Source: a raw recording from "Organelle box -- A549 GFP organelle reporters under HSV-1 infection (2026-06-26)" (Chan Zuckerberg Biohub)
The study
Live A549 human lung adenocarcinoma cells, each well carrying one GFP-tagged organelle marker, are left uninfected or infected with mCherry-tagged herpes simplex virus 1 (HSV-1) at MOI 3 and imaged on a spinning-disk confocal. For this marker the archive holds 32 infected fields (wells B5, C5) and 9 uninfected fields (well A5).

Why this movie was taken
It is one of many fields in a systematic collection pairing organelle reporters with infection, and was not chosen for what it shows. Four panels of one field: top left, GFP-tagged G3BP1 (a stress granule marker), maximum projection that may not span the cells' whole depth; top right, label-free phase, one plane; bottom left, virus mCherry, which fills infected cells, one plane; bottom right, Hoechst (DNA), one plane. Seven frames at 0, 3, 6, 9, 12, 15 and 18 h after virus was added; 0.352 µm per pixel. Contrast is fixed, with gamma 0.7 on fluorescence; the brightest parts can saturate. There is no correction for bleaching, drift or focus. Cells can move, divide or detach unseen between frames.

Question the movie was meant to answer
Do G3BP1 distribution, cell shape, nuclear DNA staining and viral mCherry signal change over 18 h after HSV-1 is added, and if so when and in which cells?

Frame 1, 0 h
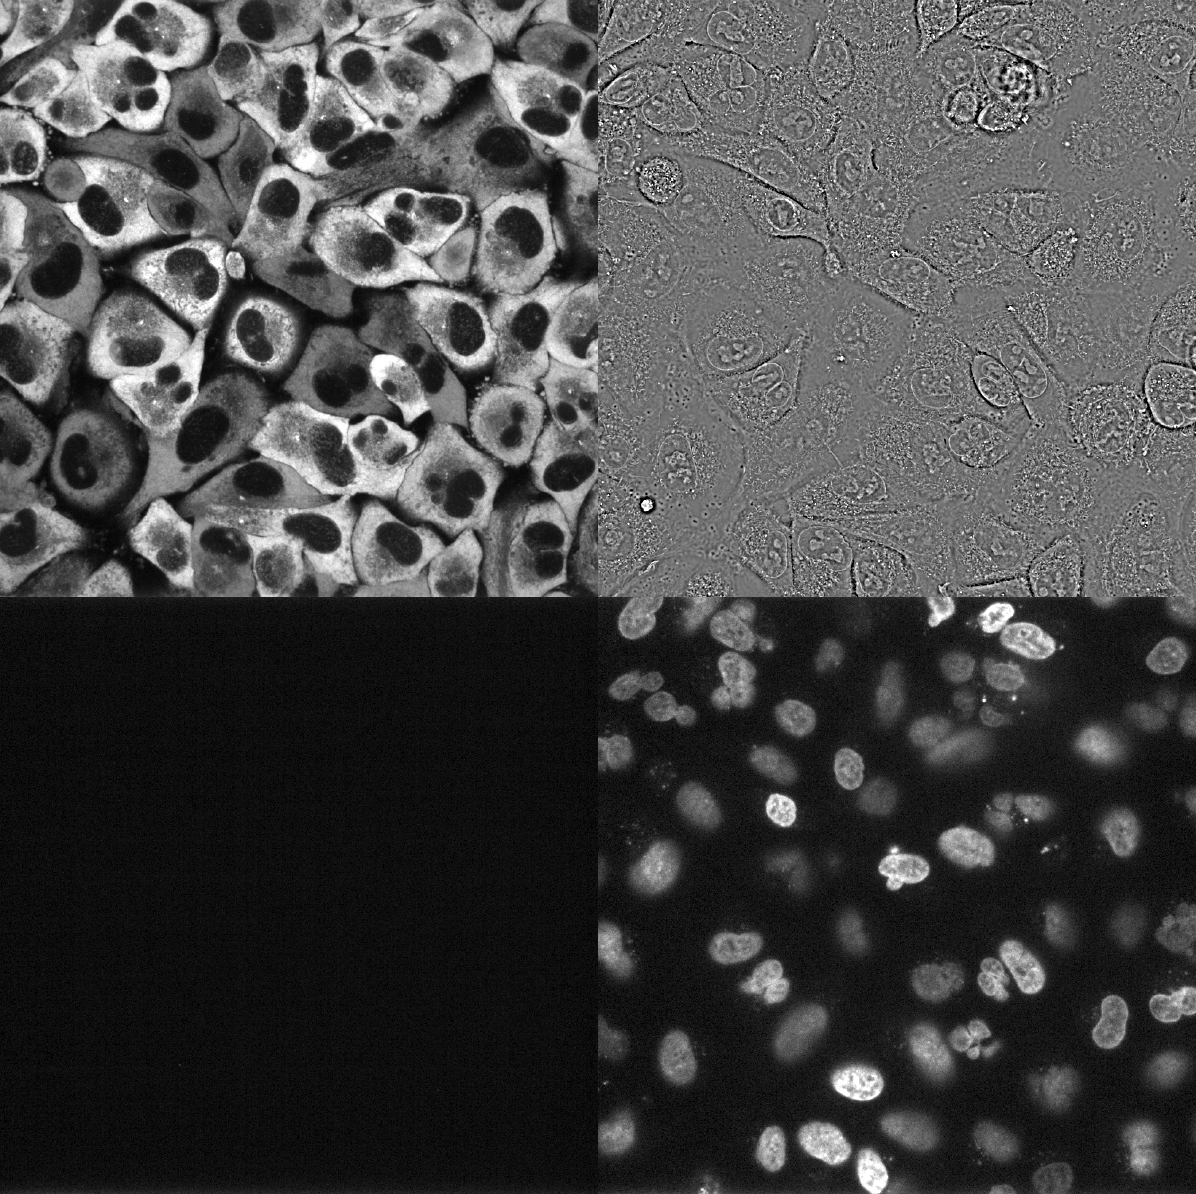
These A549 lung epithelial cells are at rest, with translation apparently not under acute stress. G3BP1 is an RNA-binding protein that normally stays dispersed in the cytosol. When eIF2α phosphorylation or another block stalls initiation, it binds the mRNA released from polysomes and condenses with it into stress granules. Here it fills the cytoplasm smoothly and is excluded from nuclei, with only a rare small speck in a few cells, too sparse to call a stress response. Its level differs severalfold between neighbours, probably because reporter expression varies.

HSV-1 will test this system. In other work, viral double-stranded RNA can activate PKR, while the viral proteins ICP34.5, Us11 and vhs limit eIF2α phosphorylation or granule build-up, so granules need not form. Viral DNA replication in the nucleus also pushes host chromatin aside.

No cell yet shows viral mCherry, as expected before viral genes are expressed; this cannot tell us which cells have taken up virus. The cells form a nearly confluent, spread sheet with clear nucleoli in phase and only a few rounded cells. Hoechst shows mostly intact oval nuclei, but several cells have lobed nuclei or multiple small ones, evidence of earlier faulty divisions that cannot be blamed on infection. Dim, blurred nuclei probably lie outside the single focal plane.

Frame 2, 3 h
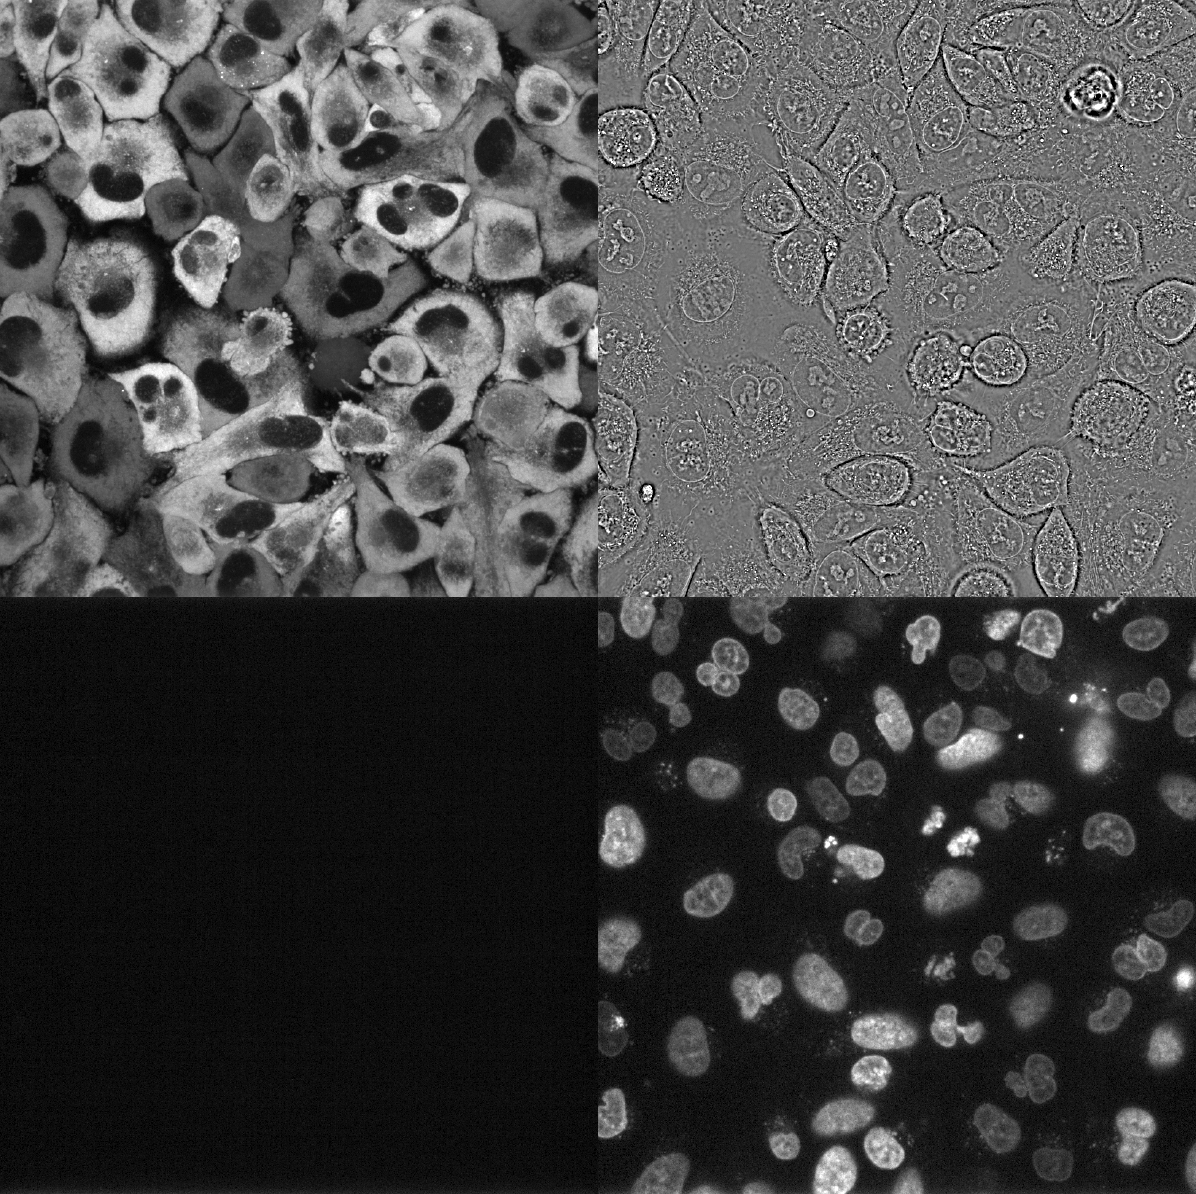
The G3BP1 system is still dispersed at 3 h: even cells that have changed shape keep a smooth cytoplasmic signal with only rare specks, so no widespread stress-granule response has begun. Nuclei look less sharply excluded overall, the signal over them rising from about 0.17 to 0.38 of the neighbouring cytoplasm, but the rise is in compact cells and flat cells keep dark nuclei. This fits thicker cells placing cytoplasm over the nucleus in the projection. No viral mCherry is visible. In other work HSV-1 ICP4 already forms nuclear foci by 2 h in Vero cells (PMC6832731), so infection may have started without enough reporter to detect.

The sheet itself has rearranged. More cells are compact and rounded, and a few have knobbly or spiky edges, suggesting that they have retracted and loosened their attachments. Uninfected fields of this set stay spread over the same 3 h, so imaging alone is an unlikely cause; an early effect of infection or of adding the inoculum is more likely. One dim rounded cell lacks a nuclear hole in its G3BP1 signal and has irregular, clumped DNA, which fits mitosis after nuclear-envelope breakdown. Two small neighbours contain bright, compact chromatin, either late division or early death. Most other nuclei remain intact, without the widespread chromatin displacement expected from advanced viral replication.

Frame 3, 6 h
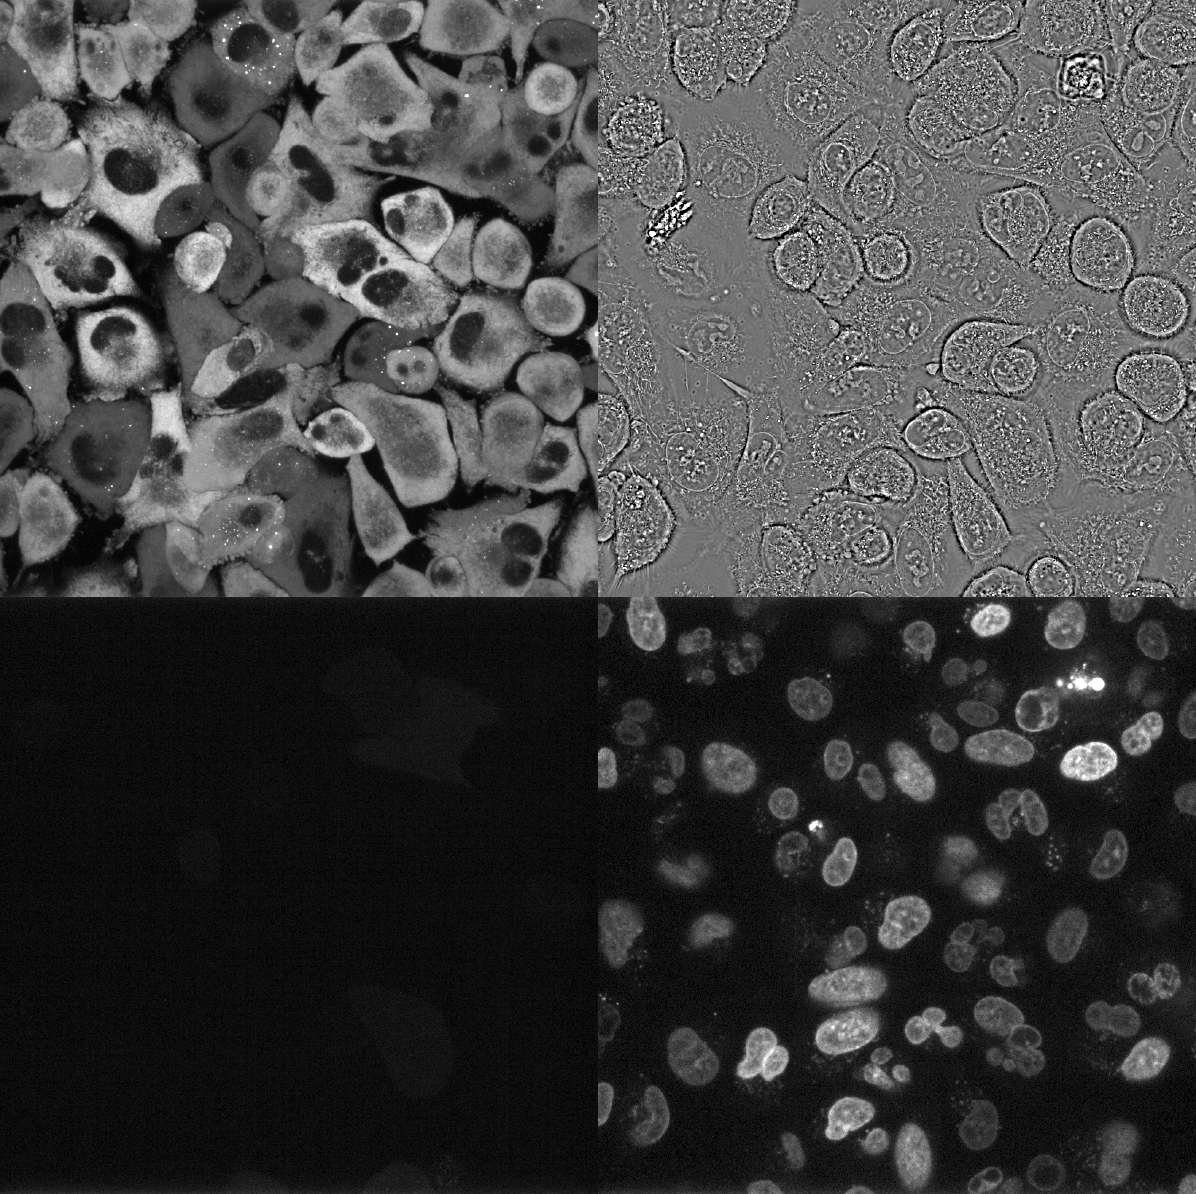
Viral gene expression has become detectable in this field: a few cells, including two large polygonal ones and a small rounded one, now carry very faint mCherry. Some nuclei in these areas have pale interiors with Hoechst pushed into rims or patches, which fits viral replication compartments starting to displace host chromatin. Similar nuclei occur where mCherry is not evident, so the reporter probably lags infection, though folded or out-of-focus nuclei could look alike.

G3BP1 is losing its nuclear exclusion in many cells, long before most show mCherry. The signal over nuclei reaches about 0.63 of the nearby cytoplasm, while uninfected fields stay near 0.2. It is highest in compact cells, where overlying cytoplasm contributes, but has begun to rise in flatter cells too.

In a minority of cells G3BP1 also condenses into scattered small cytoplasmic puncta while much stays diffuse. This fits limited stress-granule assembly after stalled translation, though G3BP1 alone cannot confirm it. The most punctate cells lack clear mCherry, whereas the clearest mCherry-positive cells stay mostly smooth. They may be at an earlier infection stage, abortively infected or stressed bystanders; viral suppression of granules is possible but unproven.

More cells have rounded, including many without mCherry. One refractile cell has fragmented, intensely stained chromatin, indicating death.

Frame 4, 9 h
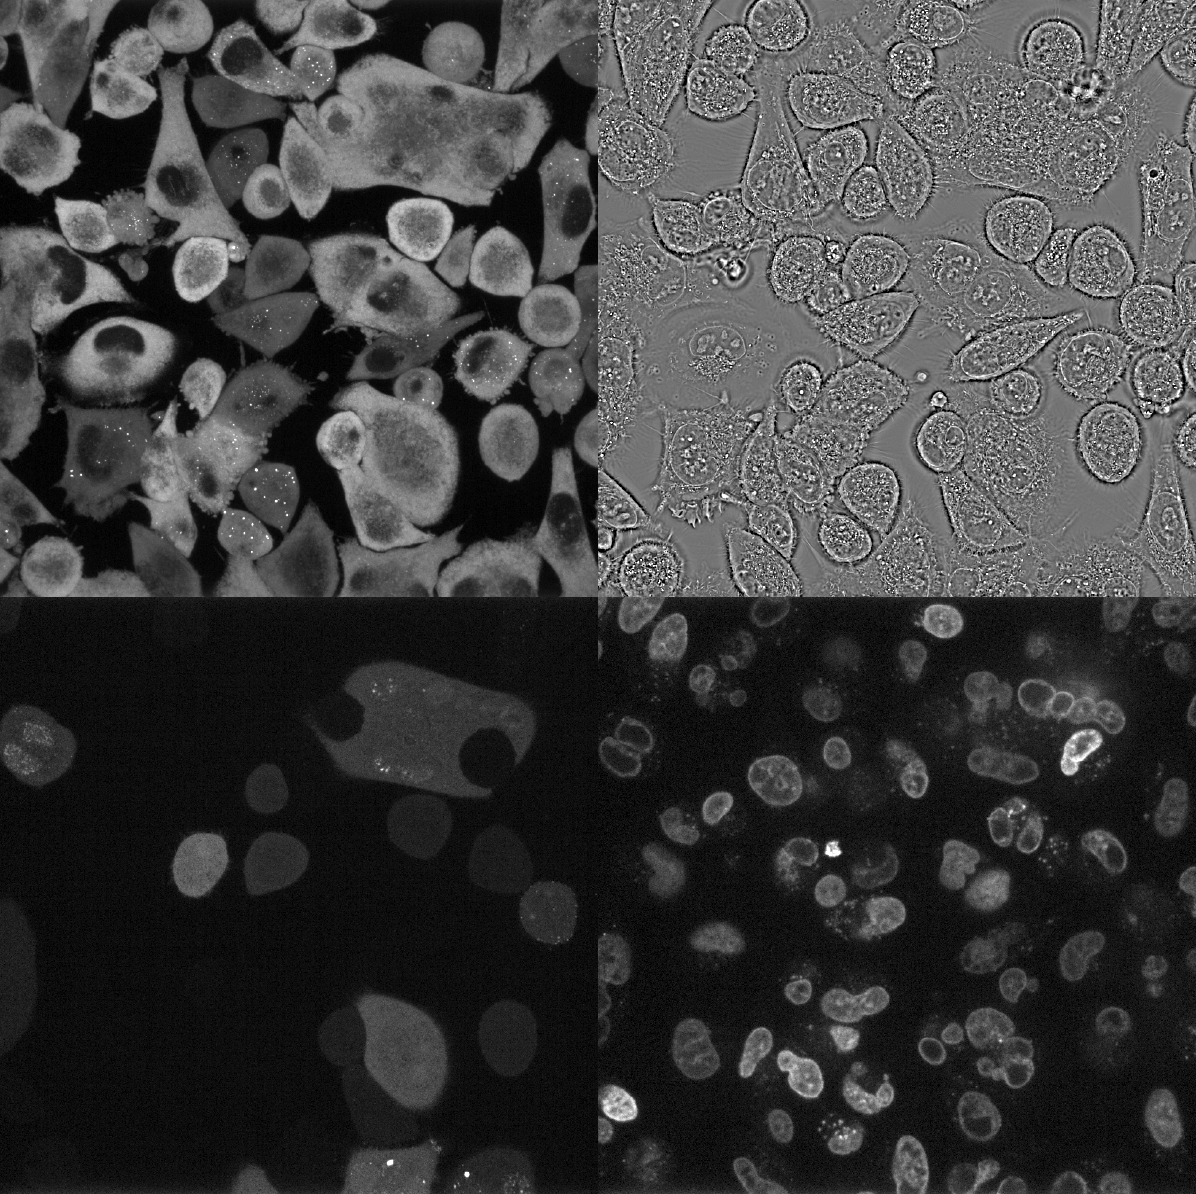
Infection has moved into strong viral gene expression in a dozen or more cells. mCherry now varies widely between them, as expected if they entered the programme at different times or with different viral doses. One rounded cell concentrates mCherry in two patches that match two nuclei whose Hoechst is reduced to a rim. This supports the earlier reading of replication compartments displacing host chromatin, with viral protein gathering inside.

G3BP1 exclusion from nuclei keeps weakening, to about 0.7 of the nearby cytoplasm, and flatter cells now share in it, so rounding explains less of the change. It is as strong without clear mCherry as with it, although some flat mCherry-free cells still have sharp dark nuclei. In the uninfected fields exclusion is intact.

G3BP1 puncta are brighter and present in more cells, several beneath the brightest mCherry cells and without clear mCherry themselves. Most mCherry-positive cells remain smooth. This strengthens the inverse relationship, but either viral suppression of granules or a stress response that restrains viral expression could produce it.

Cells have retracted, opening gaps in the sheet. The large mCherry-positive region now has one outline, several nuclei and more even G3BP1, possibly through cell fusion. Its two mCherry-free holes probably mark overlying or enclosed cells.

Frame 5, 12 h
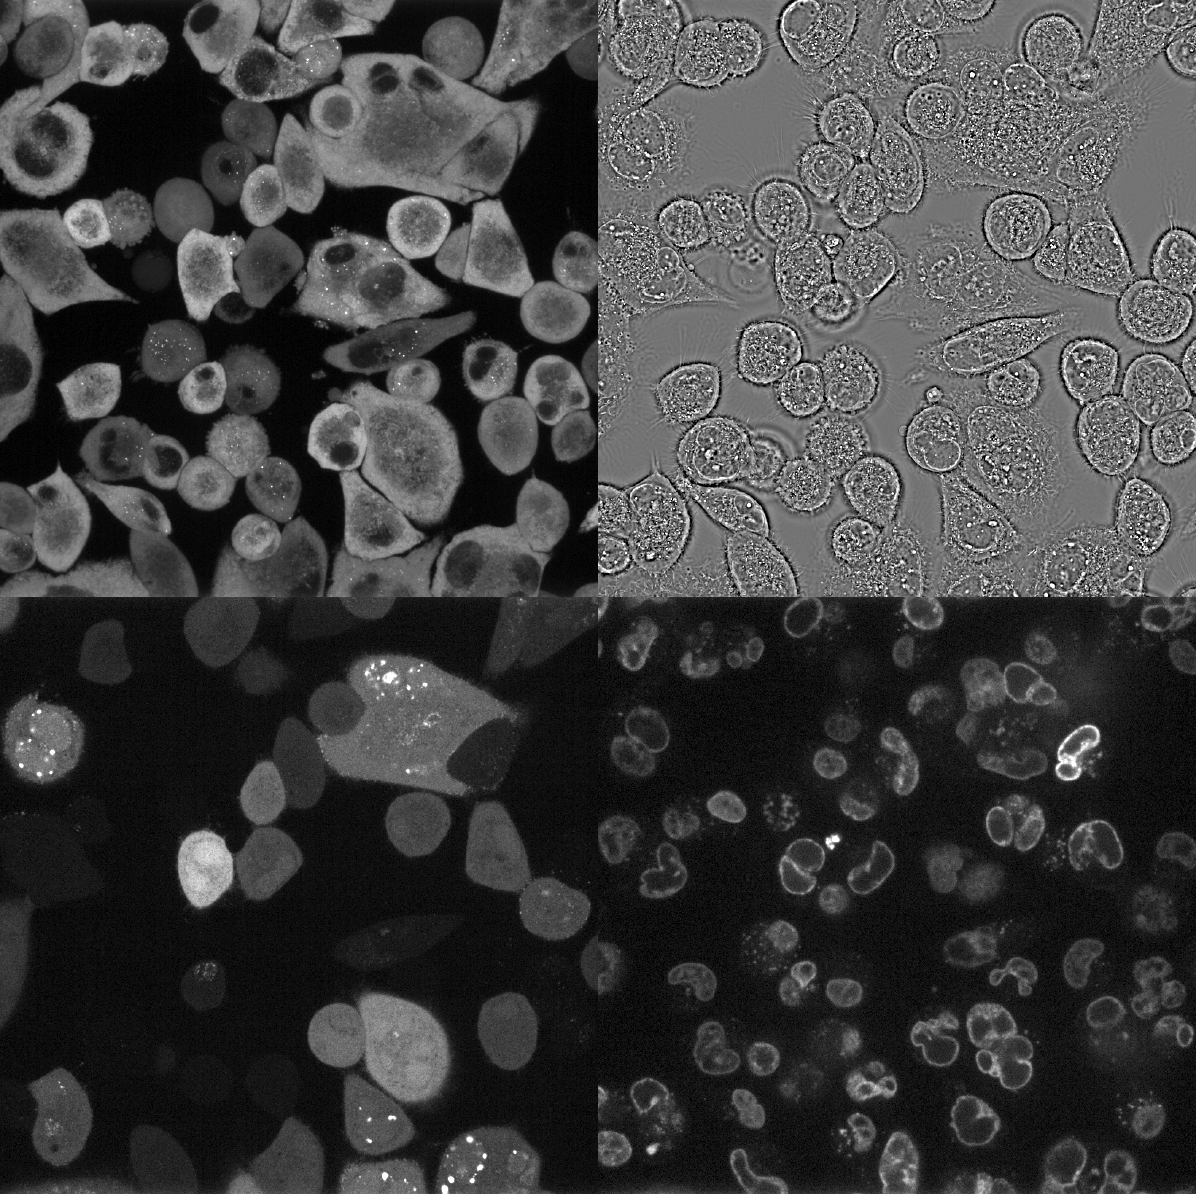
Viral expression has spread through much of the field and intensified: roughly twice as many cells carry mCherry, and several have bright foci inside nuclei or along their rims. Where foci were faint at 9 h they are now larger, probably viral protein concentrating at replication or assembly sites. More nuclei show hollow interiors with Hoechst confined to a rim, as expected if these sites displace host chromatin.

One spread cell links this to G3BP1. At 9 h its nucleus was a sharp dark hole; now Hoechst there is a rim, mCherry is barely detectable and the G3BP1 hole is gone although the cell is still flat. G3BP1 has therefore probably entered the nucleus. In other work G3BP1 colocalises with ICP0 and ICP4 in nuclei of HSV-1-infected cells (PMC11998503).

The granule response has not scaled with infection. The brightest mCherry cells remain largely smooth, and puncta have faded in the strongest 9 h responders, though a binucleate cell without clear mCherry gained some. Two cells with puncta now carry faint mCherry, so granules and viral expression can coexist; puncta may mark an early phase the virus then limits.

Spread, spiky cells have rounded into spheres, widening the gaps, consistent with loss of adhesion. The two mCherry-free holes in the large region are separate cells, and one is now mCherry-positive.

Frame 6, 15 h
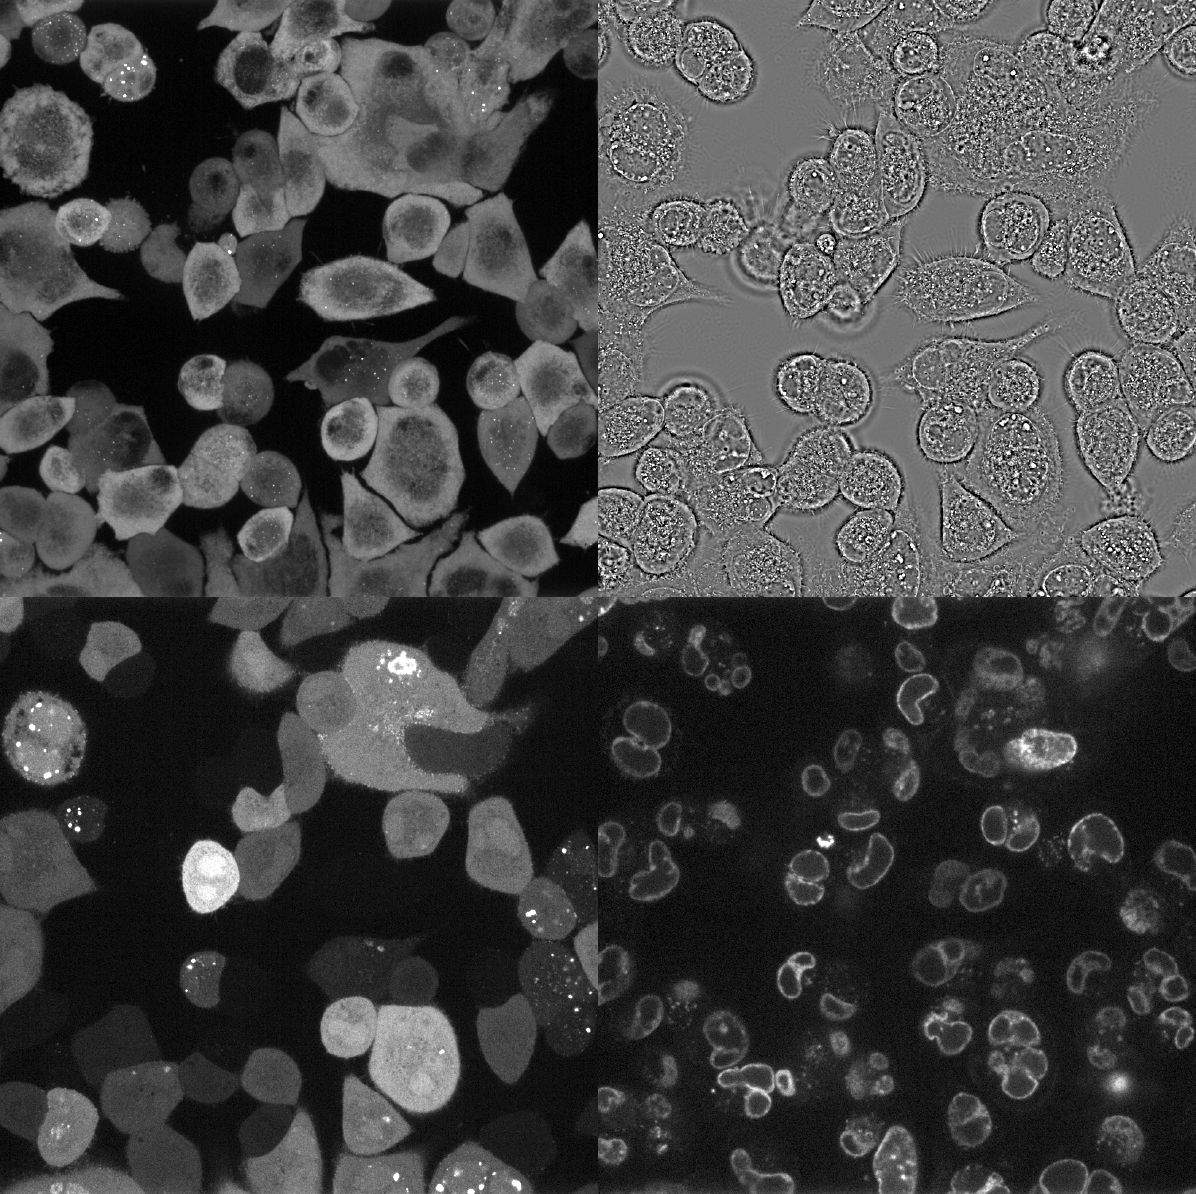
Viral expression is spreading to most of the field and deepening in cells already committed: many formerly dark cells now show faint mCherry, and the brightest cell has two mCherry-rich nuclear areas matching two nuclei with rim-like Hoechst. In the large multinucleate region, foci have gathered into a dense cluster inside one nucleus, probably viral protein at a replication or assembly site, while other small foci lie in the cytoplasm. Hollow, rim-stained nuclei are now common.

G3BP1 puncta no longer follow a simple inverse rule. One cell that was mCherry-positive and almost smooth at 12 h now has many small puncta, so the 12 h suggestion that puncta mark an early phase the virus then limits does not fit every cell. What is probably the punctate binucleate cell has retracted into a spindle and lost most of its puncta without clear mCherry, so granules can also disperse without strong reporter expression.

Loss of nuclear exclusion is now the common state of G3BP1. In most measured nuclei the signal over the nucleus is above 0.7 of the nearby cytoplasm, in flatter cells as well as rounded ones, with or without strong mCherry. Overlying cytoplasm adds to this in rounded cells, but nuclear entry probably contributes. Some cells are angular or elongated again, so rounding is not one-way.

